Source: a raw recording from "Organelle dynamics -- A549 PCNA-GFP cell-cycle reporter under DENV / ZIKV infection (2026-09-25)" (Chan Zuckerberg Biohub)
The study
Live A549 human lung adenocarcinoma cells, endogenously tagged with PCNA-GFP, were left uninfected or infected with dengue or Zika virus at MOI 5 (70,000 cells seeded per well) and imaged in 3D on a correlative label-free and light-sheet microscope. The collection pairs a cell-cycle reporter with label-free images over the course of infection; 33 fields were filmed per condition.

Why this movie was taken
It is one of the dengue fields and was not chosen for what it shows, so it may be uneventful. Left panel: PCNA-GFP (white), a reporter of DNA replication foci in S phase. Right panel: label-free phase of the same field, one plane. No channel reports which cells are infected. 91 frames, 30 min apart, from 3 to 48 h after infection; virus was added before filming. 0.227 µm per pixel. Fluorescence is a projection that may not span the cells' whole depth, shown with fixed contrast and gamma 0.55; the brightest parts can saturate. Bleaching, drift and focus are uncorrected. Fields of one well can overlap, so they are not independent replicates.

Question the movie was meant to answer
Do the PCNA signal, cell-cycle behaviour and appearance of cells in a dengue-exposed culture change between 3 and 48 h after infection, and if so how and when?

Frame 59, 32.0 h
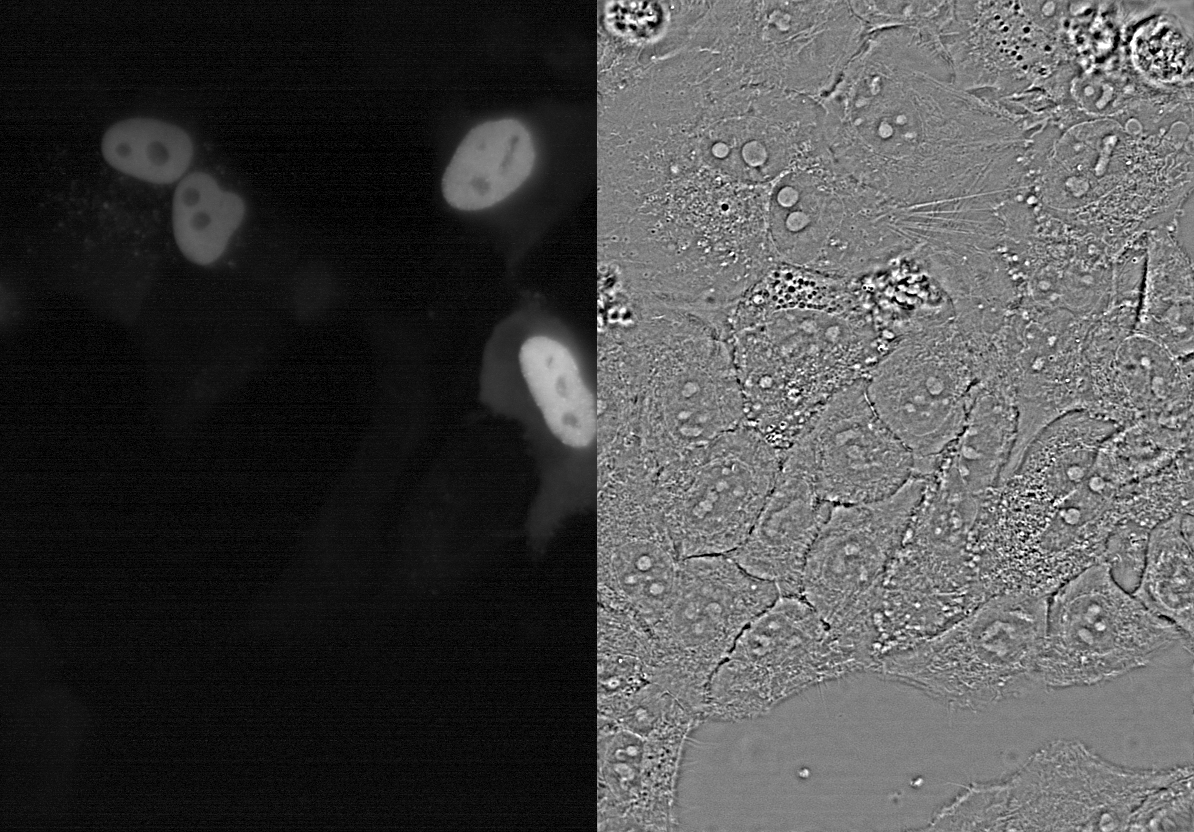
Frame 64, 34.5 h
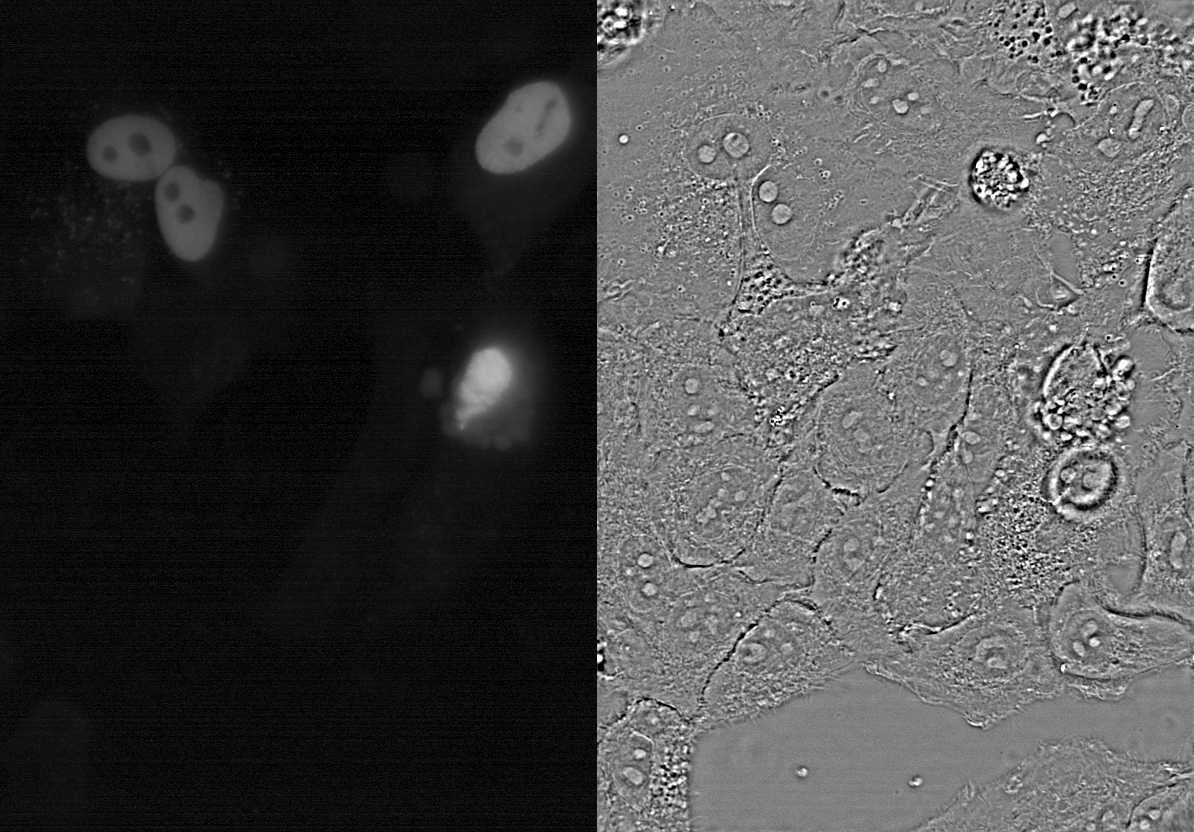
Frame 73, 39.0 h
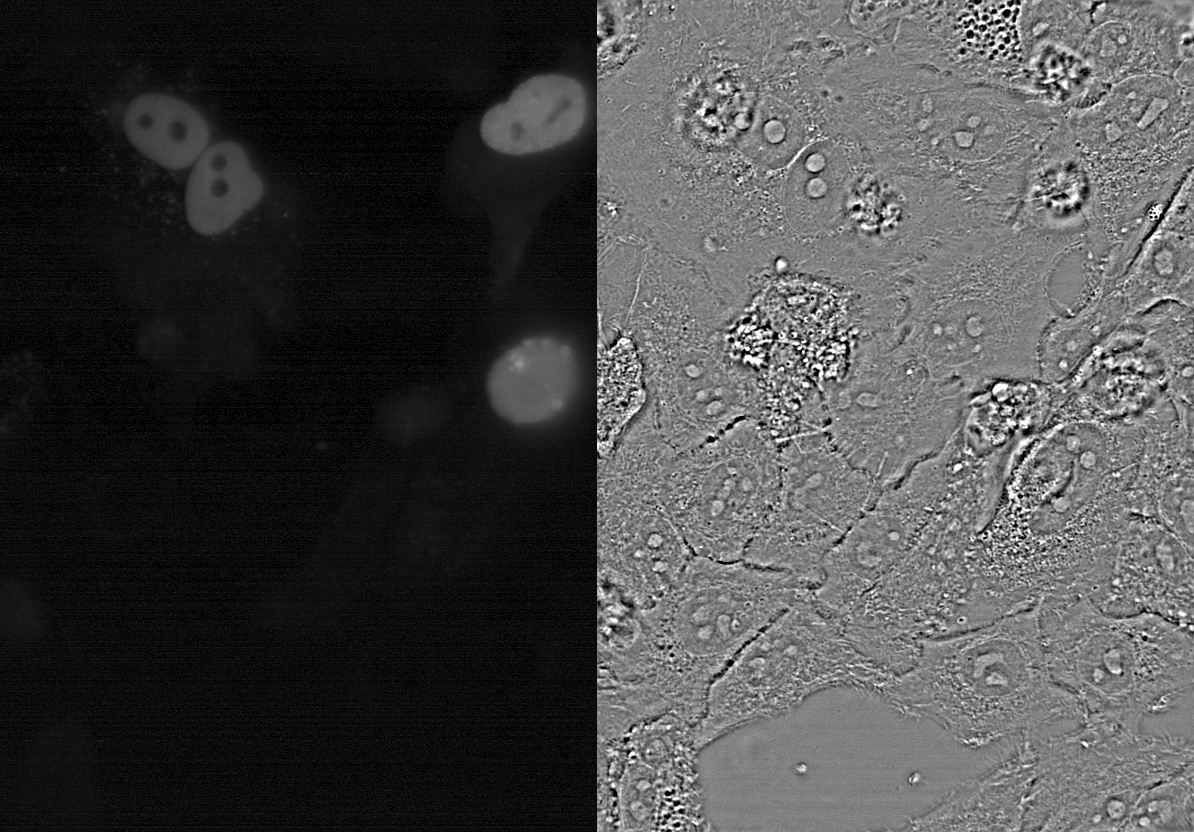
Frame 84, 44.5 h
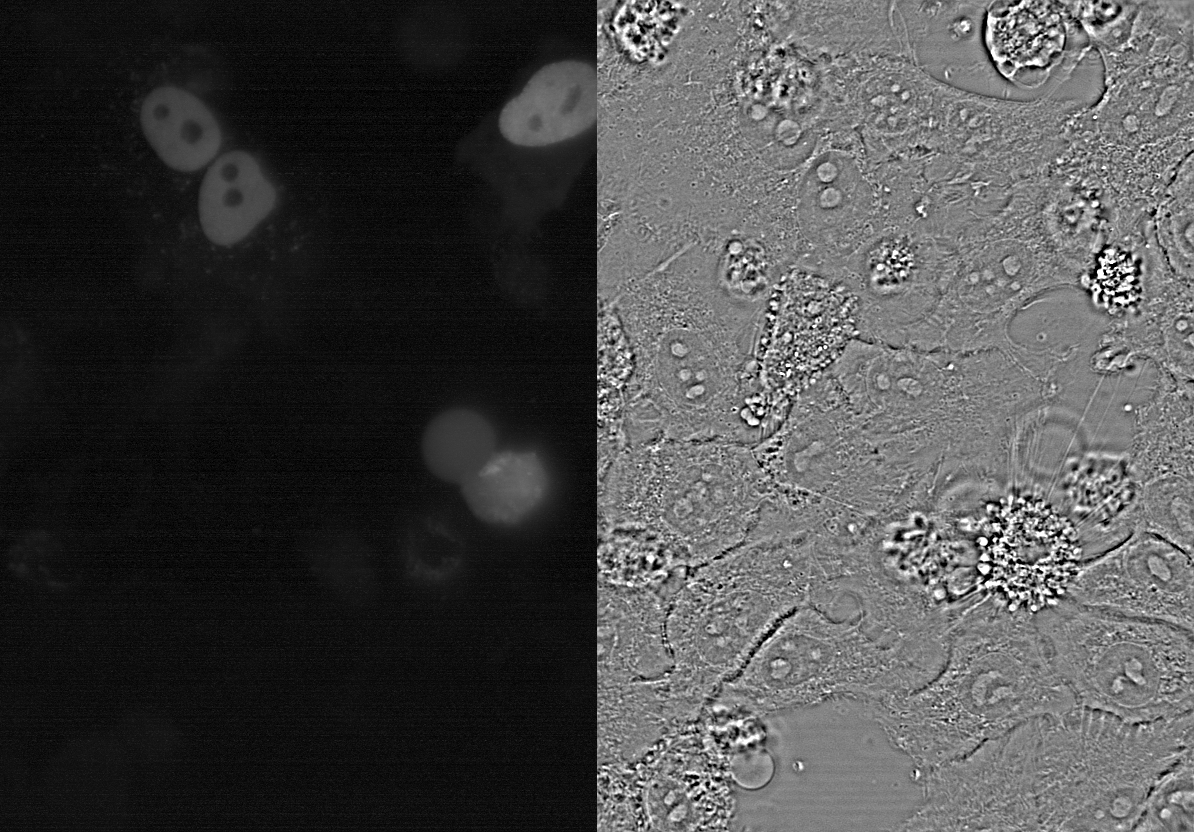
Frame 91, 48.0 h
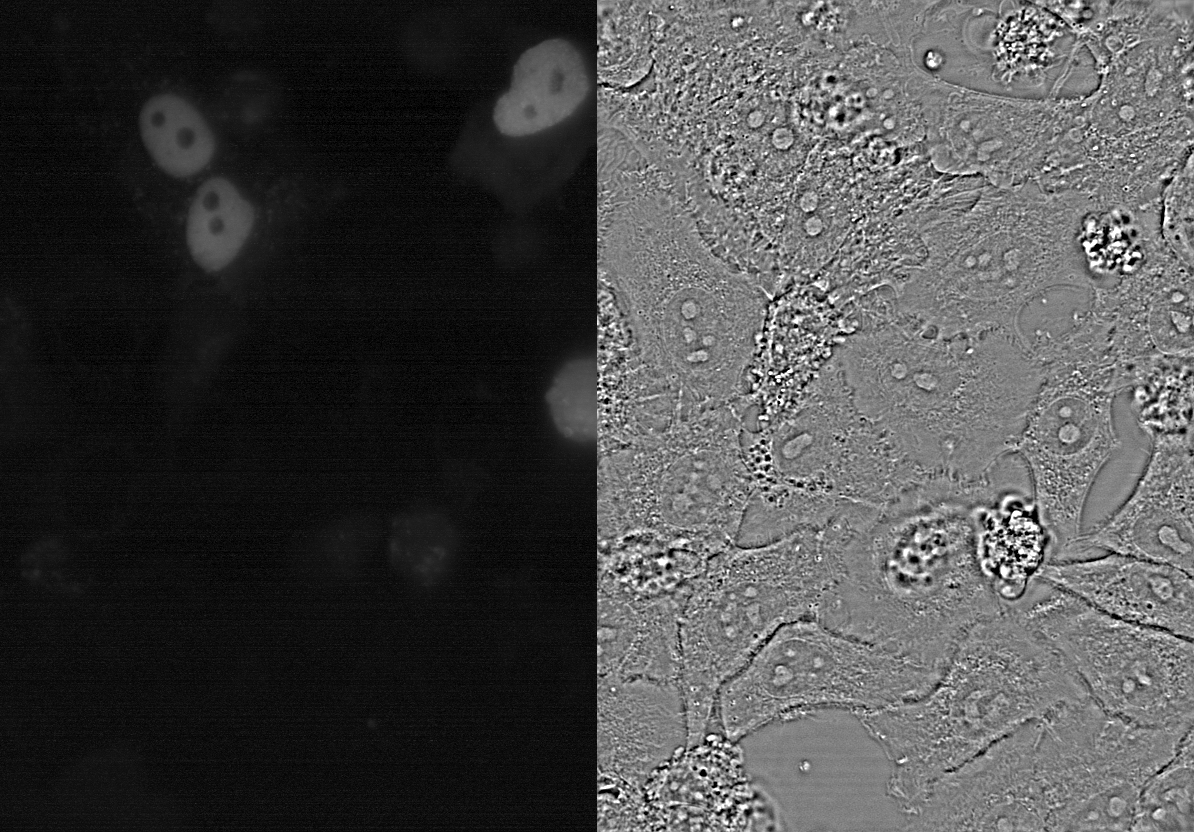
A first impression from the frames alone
A cell stays rounded within a neighbour's outline for about 10 h, and a single cell respreads there after the neighbour collapses. A non-reporter cell thickens and slides over the flat cell, then rounds up at 34.5 h. It stays smooth, with its own nucleus visible, until 44.0 h without dividing. The flat cell collapses into blebs at 44.5 h. A smooth sphere then appears at 45.0 h and spreads as one cell by about 47 h. This sequence fits entosis with escape after host death. A cell perched on top, or a long failed mitotic rounding, would look similar in one phase plane.

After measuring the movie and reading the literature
A lodged cell outlives its collapsing neighbour
In one dengue-exposed lung-cell field, a single cell sat for about ten hours on or in a flat neighbour; when the neighbour collapsed, one smooth cell, probably the same one, appeared beside the remains and spread out within two hours.

The test that would decide this, host cytoplasm above and below the lodged cell, cannot be run on one phase plane. The event is real (one event, one movie); enclosure is not shown.

At 32-34 h after dengue was added, a lens-shaped cell overlies the edge of a flat, droplet-bearing cell and also overlaps a PCNA-GFP neighbour. Between 34.0 and 34.5 h the GFP cell collapses, and in the same interval the lens rounds up over the flat cell's nucleus. Losing that neighbour is a plausible trigger, but this is one coincidence.

At first the two are stacked: the flat cell's nucleoli and nuclear fold, present hours earlier, show through the round outline. Some of what was read as the round cell's own nucleus is therefore its neighbour's. From about 38 h its outline is oval, its own nuclear ring appears, and the neighbour's nucleoli lie along or beyond its edge. Its edge contrast falls from 95-103 to 50-81 grey levels, against 99-176 for a perched cell in another dengue field. The outer nucleoli stand 13.8-15.9 um apart in 7 of 7 frames, beyond 8.6-12.9 um in 19 earlier frames. The simplest inference is that the cell settled into its neighbour's surface or margin. Two cautions: spacing had already drifted by 2.5 um with nothing lodged there, and flattening or focus alone could weaken the edge.

At 44.5 h the flat cell contracts into blebs. Half an hour later a smooth sphere touches the corpse, and by 46.5-47 h it has spread as one cell. The other ring is a GFP-filled bleb. No alternative smooth round cell is visible just before, so identity is likely (about 80%), though the centre shifts about 20 um across a frame showing only a blurred arc.

The single plane could create the look of enclosure from simple overlap. It could not create the collapse or respreading. Excerpting is not the cause: all frames are present at 30 min spacing with small shifts. The GFP projection showed no exclusion hole and cannot decide depth.

Entosis with live release is already known: reviews report 12-18% of inner cells released in two breast lines, residence of 12 h or more and a deformed host nucleus. An open pocket or perched position is more likely here than full enclosure. Prolonged mitosis is unlikely, given the nuclear ring and absence of division.

No repeat was found in 0 of 5 other movies, sampled by eye. Nothing ties the event to dengue. The archive's phase volume at 39-43 h would settle enclosure.

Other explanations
1. Perched on top or in an open pocket, 45%. For: it overlapped two neighbours as a lens and rounded when one collapsed; host structures seen through it; C_3_0267 shows a cell riding over a flat cell for hours. Against: later weak edge and shifted nucleoli.
2. Full entosis with release at host death, 25%. For: nucleolar spacing, droplets around its edge, 9.5 h residence, release at collapse. Against: no enclosing membrane seen, margin position, baseline drift of nucleoli, GFP uninformative.
3. Wedged under or between cells, 10%. For: droplets cross its outline. Against: it leaves as an unspread sphere.
4. Respreading cell from elsewhere, 20%. For: the centre moves about 86 px (20 um) from frame 83 to 85, with only a faint out-of-focus arc at frame 84. Against: no other smooth round cell nearby at 43-44 h; the other ring is the GFP bleb.
5. Prolonged or failed mitosis, under 5% as an account of the lodged phase. Against: nuclear ring with nucleolus at 37.5-41 h, oval shape, no division.
6. Dengue-specific effect: not testable; one event, no infection marker.

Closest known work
Nearest: PMC9102690 (opened), entosis review: an inner cell may stay viable 12 h or longer, the vacuole deforms the host nucleus, and 12-18% of internalised cells were released in MCF7/MCF10A, looked normal and could divide. Same: hours of residence, displaced host nucleus, live release. Differs: enclosure established; the passages read do not describe infection or release by host collapse. Left as new: at most one possible example in dengue-exposed A549, released as the host collapses.
PMC10907354 (opened): same release figures and crescent host nucleus.
PMC5505699 (opened): entosis of adherent epithelial cells during or shortly after mitosis; most inner cells die. Here no mitosis was seen at entry and the cell lived.
PMC5624876 (opened): entosis stages in adherent A431 and MCF7; release attributed to missing junctions. No virus in the passages read.
PMC6249643 (not opened; opening lines): label-free imaging of viral cytopathic effects. PMC9640912 (not opened; opening lines): live dengue ER reporter. Neither opening mentions cell-in-cell.
Searches joining dengue, flavivirus or virus with entosis returned no report of this sequence; weak evidence of absence.

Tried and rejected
Automatic linking of host nucleoli failed after frame 63 (tracks merged) and mis-centred nucleolus 3 in earlier frames; replaced by hand seeds. A control on the uncontacted GFP nuclei failed (segmentation gave 5 usable values), so the only baseline is the host's own earlier frames. GFP exclusion was uninformative: near background, with the dead reporter glowing into the site. Tracing the lodged cell to the 23.0 h division was attempted; identity is lost at 29.5-31.5 h. Crescent-ringed Zika cells were inspected and not counted.

